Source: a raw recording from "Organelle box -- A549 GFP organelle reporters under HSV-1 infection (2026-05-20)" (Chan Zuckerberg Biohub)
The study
Live A549 human lung adenocarcinoma cells, each well carrying one of eight GFP-tagged organelle markers, are left uninfected or infected with mCherry-tagged herpes simplex virus 1 at MOI 3 and imaged every 3 h on a spinning-disk confocal.

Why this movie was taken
It is one of 9 uninfected control fields for the LAMP1 marker, for comparison with 15 infected fields from well B3. No virus was added here. Four panels show one field: top left, GFP-LAMP1 (lysosome marker), maximum projection that may not span the full cell depth; top right, label-free phase, one plane; bottom left, the virus's mCherry channel, one plane; bottom right, Hoechst (DNA), one plane. 0.349 µm per pixel. Only 8 frames, at 0, 3, 6, 9, 12, 15, 18 and 21 h after virus was added to the infected wells; cells can move, divide or detach unseen between frames. Fluorescence is reduced in size, with fixed contrast and gamma 0.7; the brightest parts can saturate. Bleaching, drift and focus are uncorrected. Fields of one well may overlap and are not independent replicates. The field was not chosen for what it shows.

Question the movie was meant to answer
Without virus, do the LAMP1 signal, cell outlines, nuclei and mCherry channel change over 21 h, and if so how?

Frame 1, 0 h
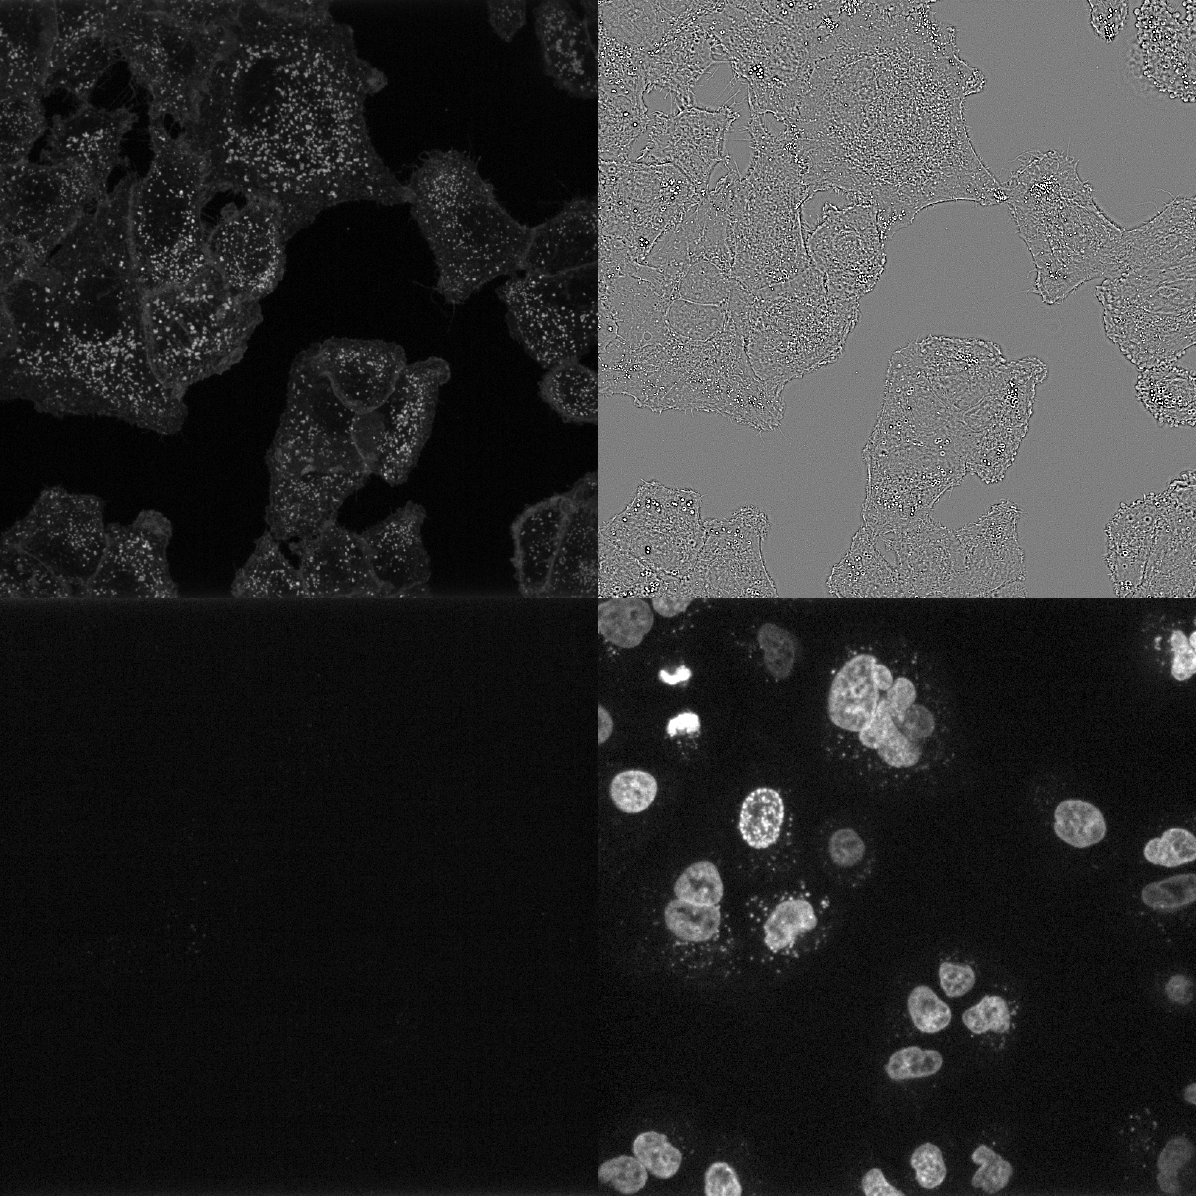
These A549 cells, an epithelial line from a lung adenocarcinoma, are growing as flat islands separated by bare substrate. LAMP1 is a heavily glycosylated protein of the late endosome and lysosome membrane. It normally travels from the Golgi to these degradative compartments, partly by way of the cell surface. HSV-1 can reorganise host membranes and chromatin, so this virus-free field shows how much change comes from growth, migration and imaging alone.

At 0 h the cells look well spread and active. GFP-LAMP1 marks many separate puncta, often gathered beside the nucleus, and a weaker outline of cell borders suggests that some of the tagged protein sits at the plasma membrane. Two compact, facing DNA masses in the upper-left island are probably sister chromosome sets in late division, though dying nuclei can also condense. A nearby nucleus with coarse, bright chromatin grains may be entering prophase. One very large cell holds a cluster of unequal nuclear lobes, suggesting earlier failed division or fusion, so multinucleation here needs no virus.

Hoechst also labels cytoplasmic specks around several nuclei. In the lysosome-rich cell with a kidney-shaped nucleus they tend to coincide with LAMP1 puncta, perhaps because the dye is trapped in acidic lysosomes. The mCherry channel is nearly empty. Its few faint specks lie on LAMP1 puncta, strongest in that same cell but present in several others, so they are probably lysosomal autofluorescence.

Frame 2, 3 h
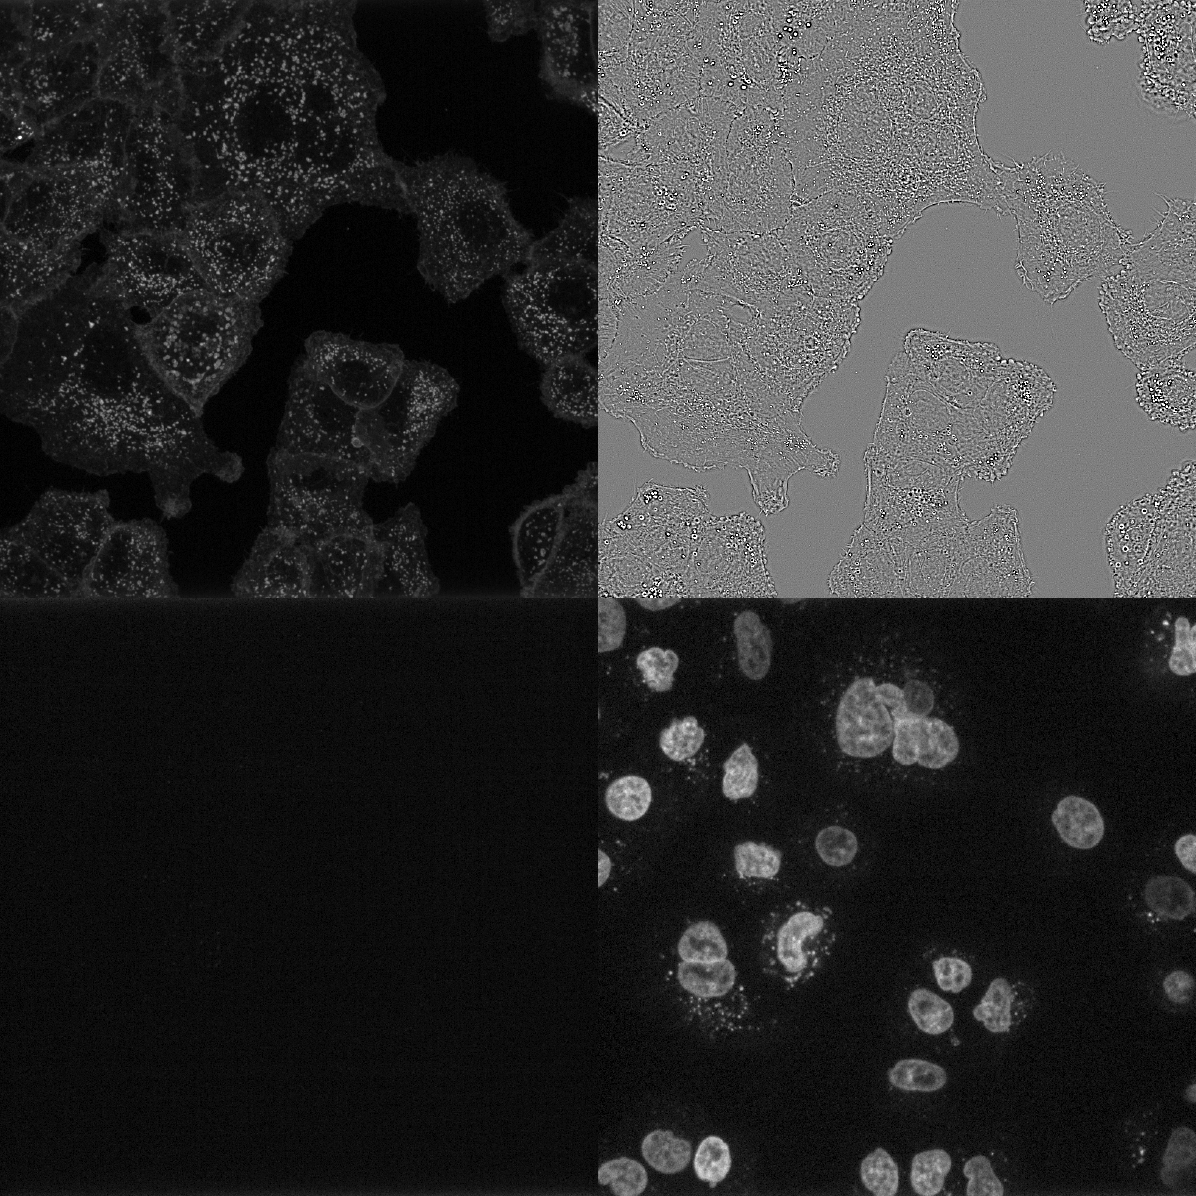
Two cells have probably completed division. In the upper-left island, the facing DNA masses have been replaced by two separate, slightly crumpled interphase-like nuclei. This supports late mitosis over death, because daughter chromatin decondenses inside new nuclear envelopes whereas dying nuclei stay condensed. The coarse-grained nucleus nearby is gone, and two smaller nuclei now flank its place, as expected if it was in prophase and divided unseen between frames. LAMP1 puncta surround both members of this new pair, so each daughter probably inherited lysosomes.

The neighbouring cells have closed most of the gaps in this island, probably by spreading, helped by daughters flattening again after mitosis. The binucleate cell at the island's lower edge has pushed two blunt protrusions onto bare substrate, while its lysosomes remain gathered beside its nuclei. The giant cell's nuclear lobes have shifted, though a single plane cannot show whether any merged.

LAMP1 remains punctate and mCherry nearly empty, so this remodelling needs no virus.

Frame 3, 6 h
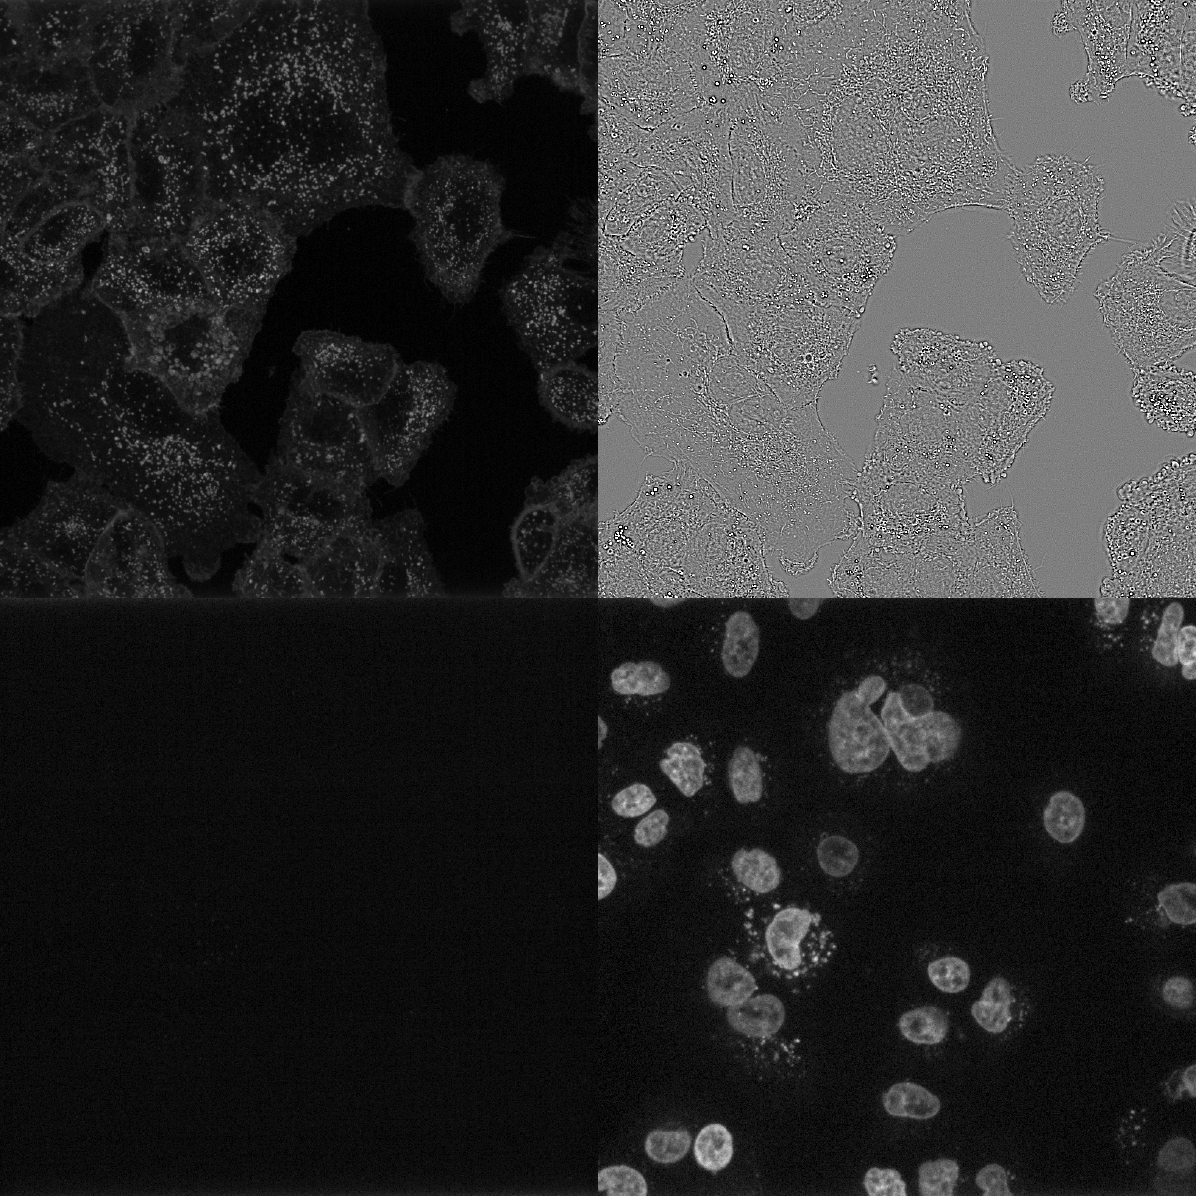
The binucleate cell has migrated toward the central island and now meets it, closing the bare gap between them. A broad, thin lamella has replaced its two blunt protrusions, and both nuclei have moved with the cell body. Its densest LAMP1 cluster lies ahead of the nuclei, on the advancing side, probably because dynein gathers lysosomes near a centrosome facing that way. Contacts also loosen: the lone cell across the gap has narrowed, leaving only a thin strand to its right-hand neighbour, probably a retraction fibre.

Another cell, at the left edge, has probably divided, since two smaller nuclei lie side by side where one round nucleus was. Some crumpled nuclei in this island are now smoother. The giant cell's lobes have rearranged but remain distinct.

Hoechst specks around the kidney-shaped nucleus are brighter and coarser, within a LAMP1-rich zone, fitting continued dye trapping in lysosomes. LAMP1 stays punctate and mCherry nearly empty.

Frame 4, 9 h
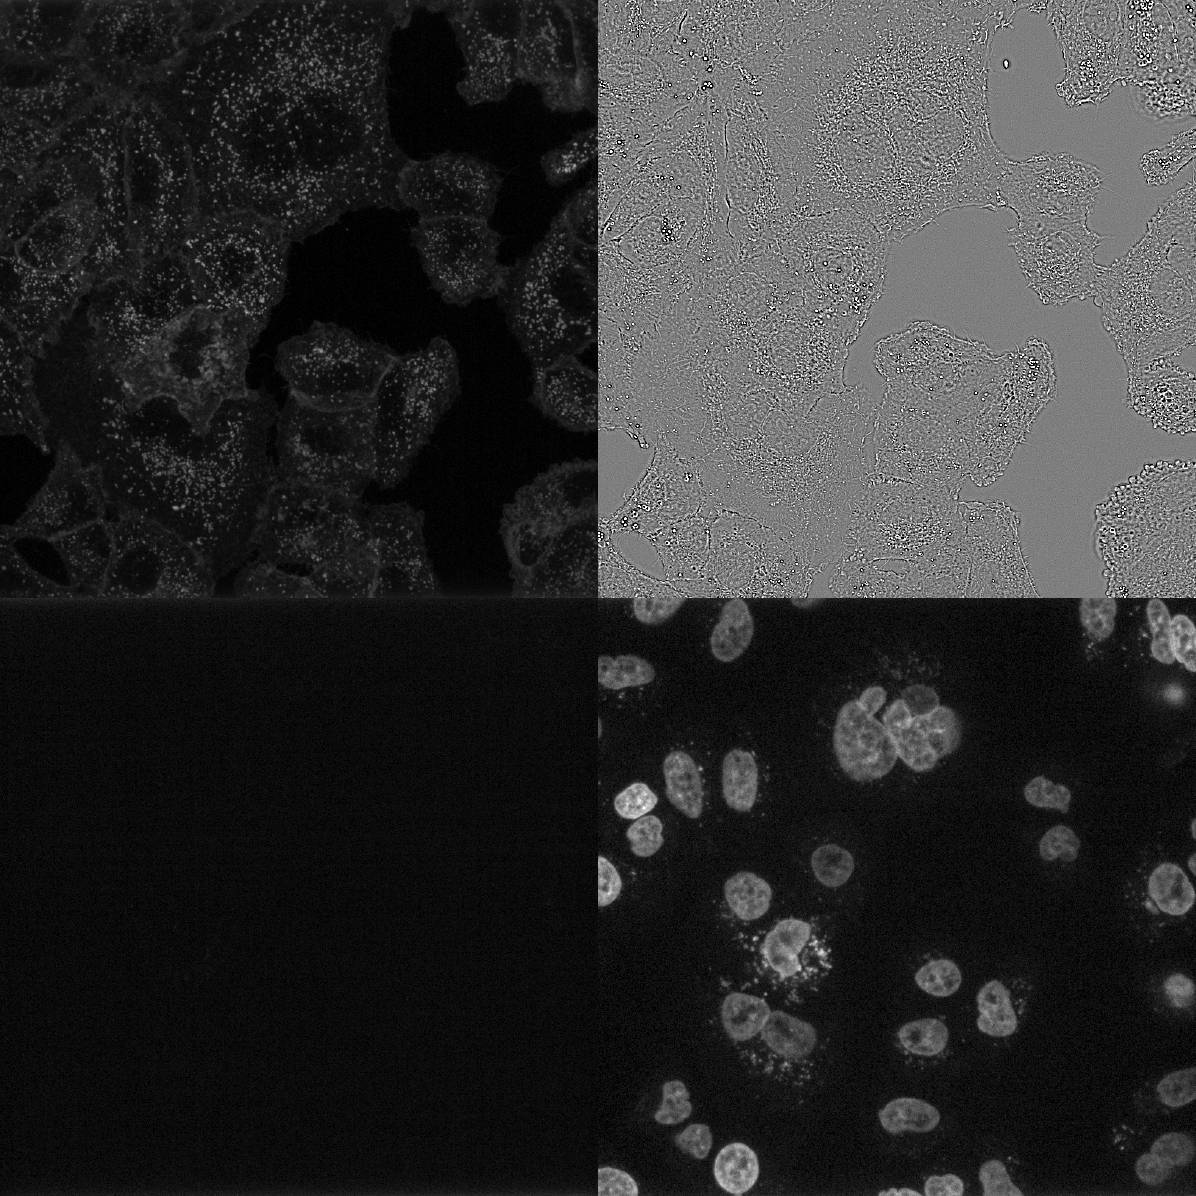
The lone cell across the gap has probably divided. Two smaller, indented nuclei replace its single oval one, and a LAMP1-lined border now separates two cells. Both daughters contain LAMP1 puncta, so lysosomes were again shared out. They are already flat, so mitosis and respreading fitted unseen within 3 h. The pair keeps its link to the giant cell's side, and a broad contact has replaced the thin strand to the right-hand neighbour. The earlier narrowing may therefore have been shape change before division.

Another division is likely at the lower left, where two small, irregular nuclei occupy the place of one. A compact cell packed with bright LAMP1 puncta has also entered across the right edge; its nucleus is not yet in view.

The binucleate cell's nuclei have moved farther toward the central island, and its contact there has widened. Bare gaps have opened behind it and among the lower-left cells, consistent with rear retraction and local contact loss. One crumpled nucleus in the upper-left island is now a smooth oval, perhaps as its cell flattened.

LAMP1 remains punctate in most cells, but in the cell with the kidney-shaped nucleus the once sharp puncta have softened into a haze round the nucleus, perhaps from lysosome crowding, swelling or signal loss. Its Hoechst specks persist, and mCherry stays nearly empty.

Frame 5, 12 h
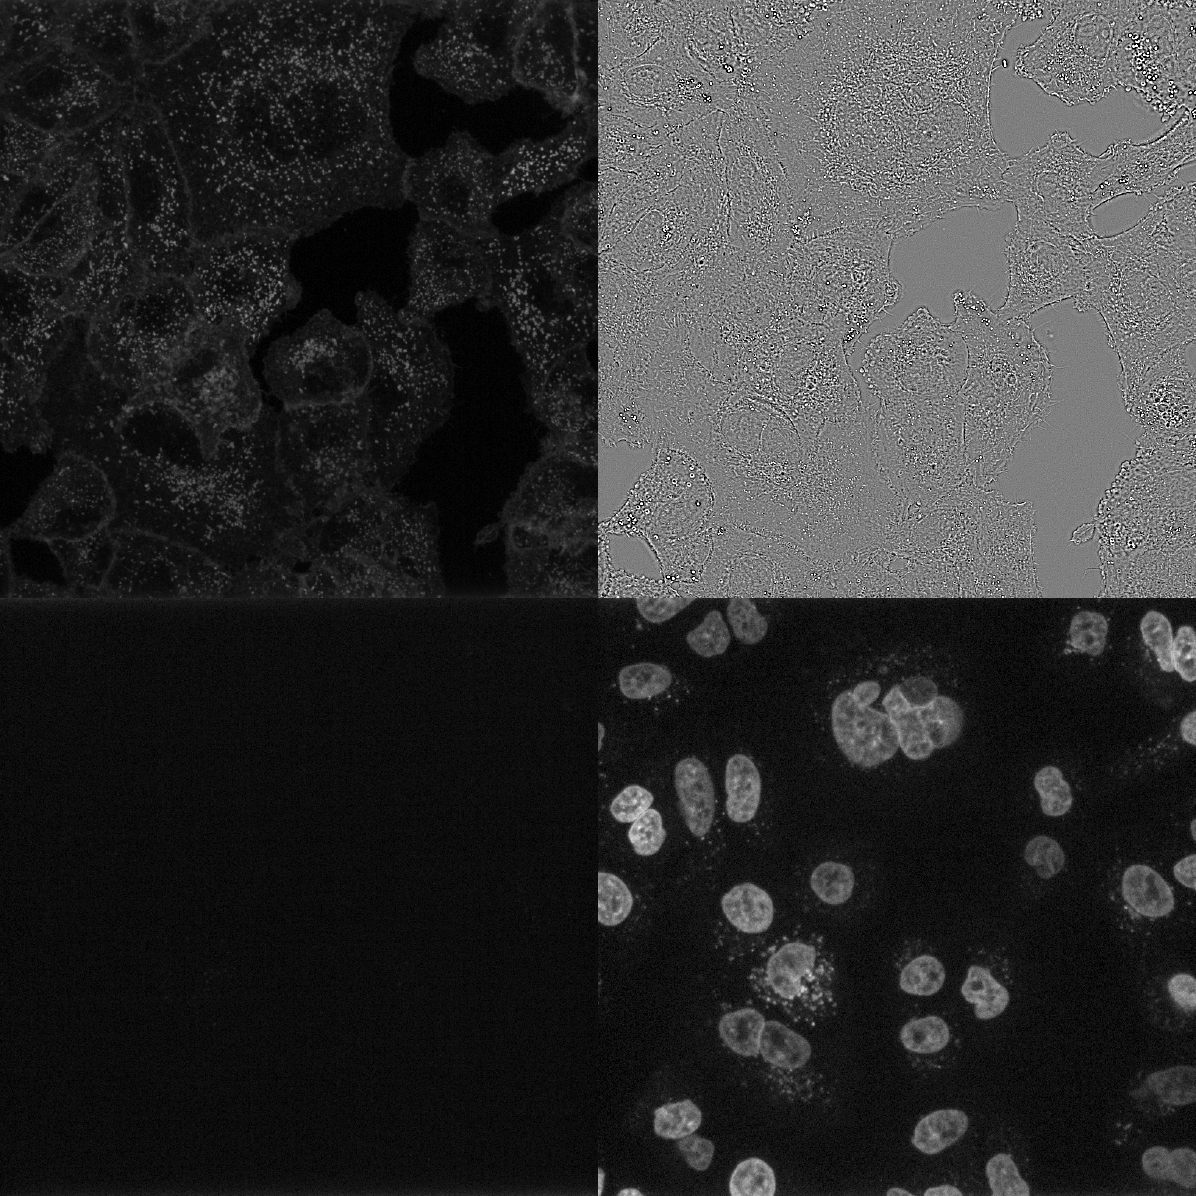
The islands are knitting together, mostly by spreading and migration. The compact cell at the right edge has flattened into a long bridge reaching the upper daughter of the former lone cell, leaving a small window of bare substrate below it. A nucleus that probably belongs to the bridge now shows at the edge of the field, with Hoechst specks and LAMP1 puncta strung along the extended body, as expected if lysosomes are carried on microtubules into a lengthening cell. Below the daughter pair, a central-island cell has extended a protrusion that meets the lower daughter, dividing the large bare area in two.

Growth probably continues too: at the top of the upper-left island, two smaller nuclei lie where one large oval was, although one could have moved in from outside. The upper nucleus of the recent lower-left pair is larger and smoother, fitting postmitotic nuclear expansion.

In one central-island cell, LAMP1 puncta have gathered more tightly beside the nucleus. In the cell with the kidney-shaped nucleus, the LAMP1 haze has drawn together on one side of the nucleus, as when dynein brings lysosomes toward the centrosome; its Hoechst specks look dimmer, perhaps from a focus shift. The giant cell's lobes barely changed, and mCherry remains nearly empty.

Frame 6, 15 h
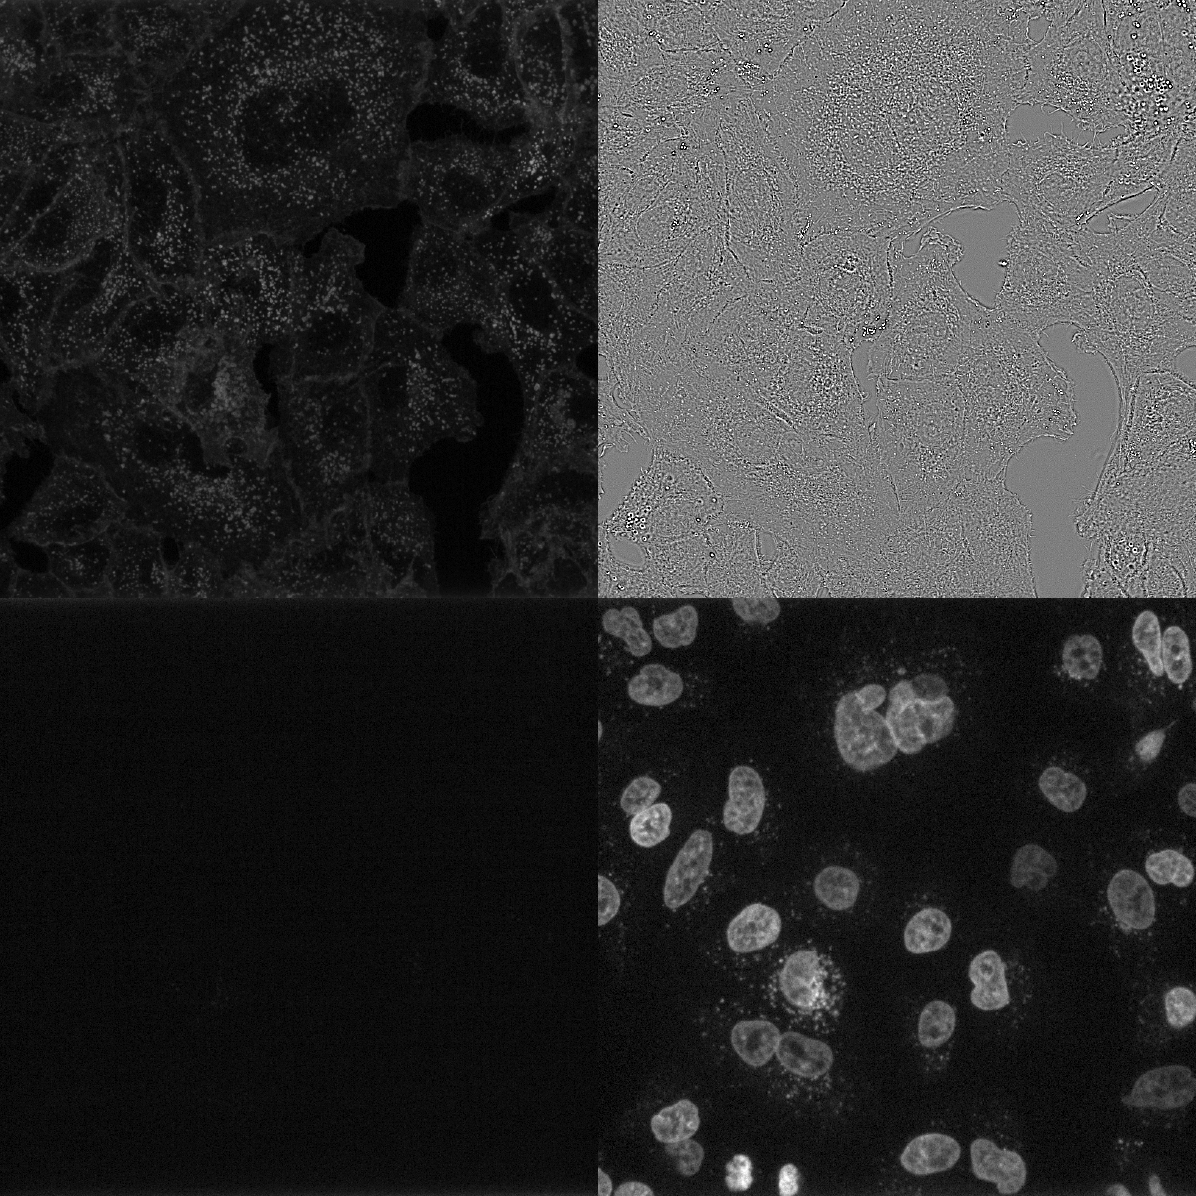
Division and closure of the bare gaps continue. At the lower left, one oval nucleus has been replaced by two small, compact, bright DNA masses lying apart, probably daughters in telophase or very early G1; this is the most recent division caught since 0 h.

The central-island cell whose LAMP1 puncta had gathered tightly has moved toward the bare area above it. Its lamella now fills much of that space and its nucleus has followed. The cluster had lain on this leading side of the nucleus, suggesting polarisation before the move, and has since loosened. Its neighbour is spreading into the right-hand lane, with LAMP1 puncta again on the advancing side.

The bridge cell's nucleus has probably slid back into the bridge, now small and drawn to a point, as if squeezed or pulled, though early death is possible. The upper daughter's nucleus has enlarged slightly. The giant cell's puncta still ring its nuclear lobes, much as they have since 3 h, so this non-dividing cell holds a stable lysosome layout. In the cell with the kidney-shaped nucleus, LAMP1 stays gathered on one side of the nucleus. mCherry remains nearly empty.

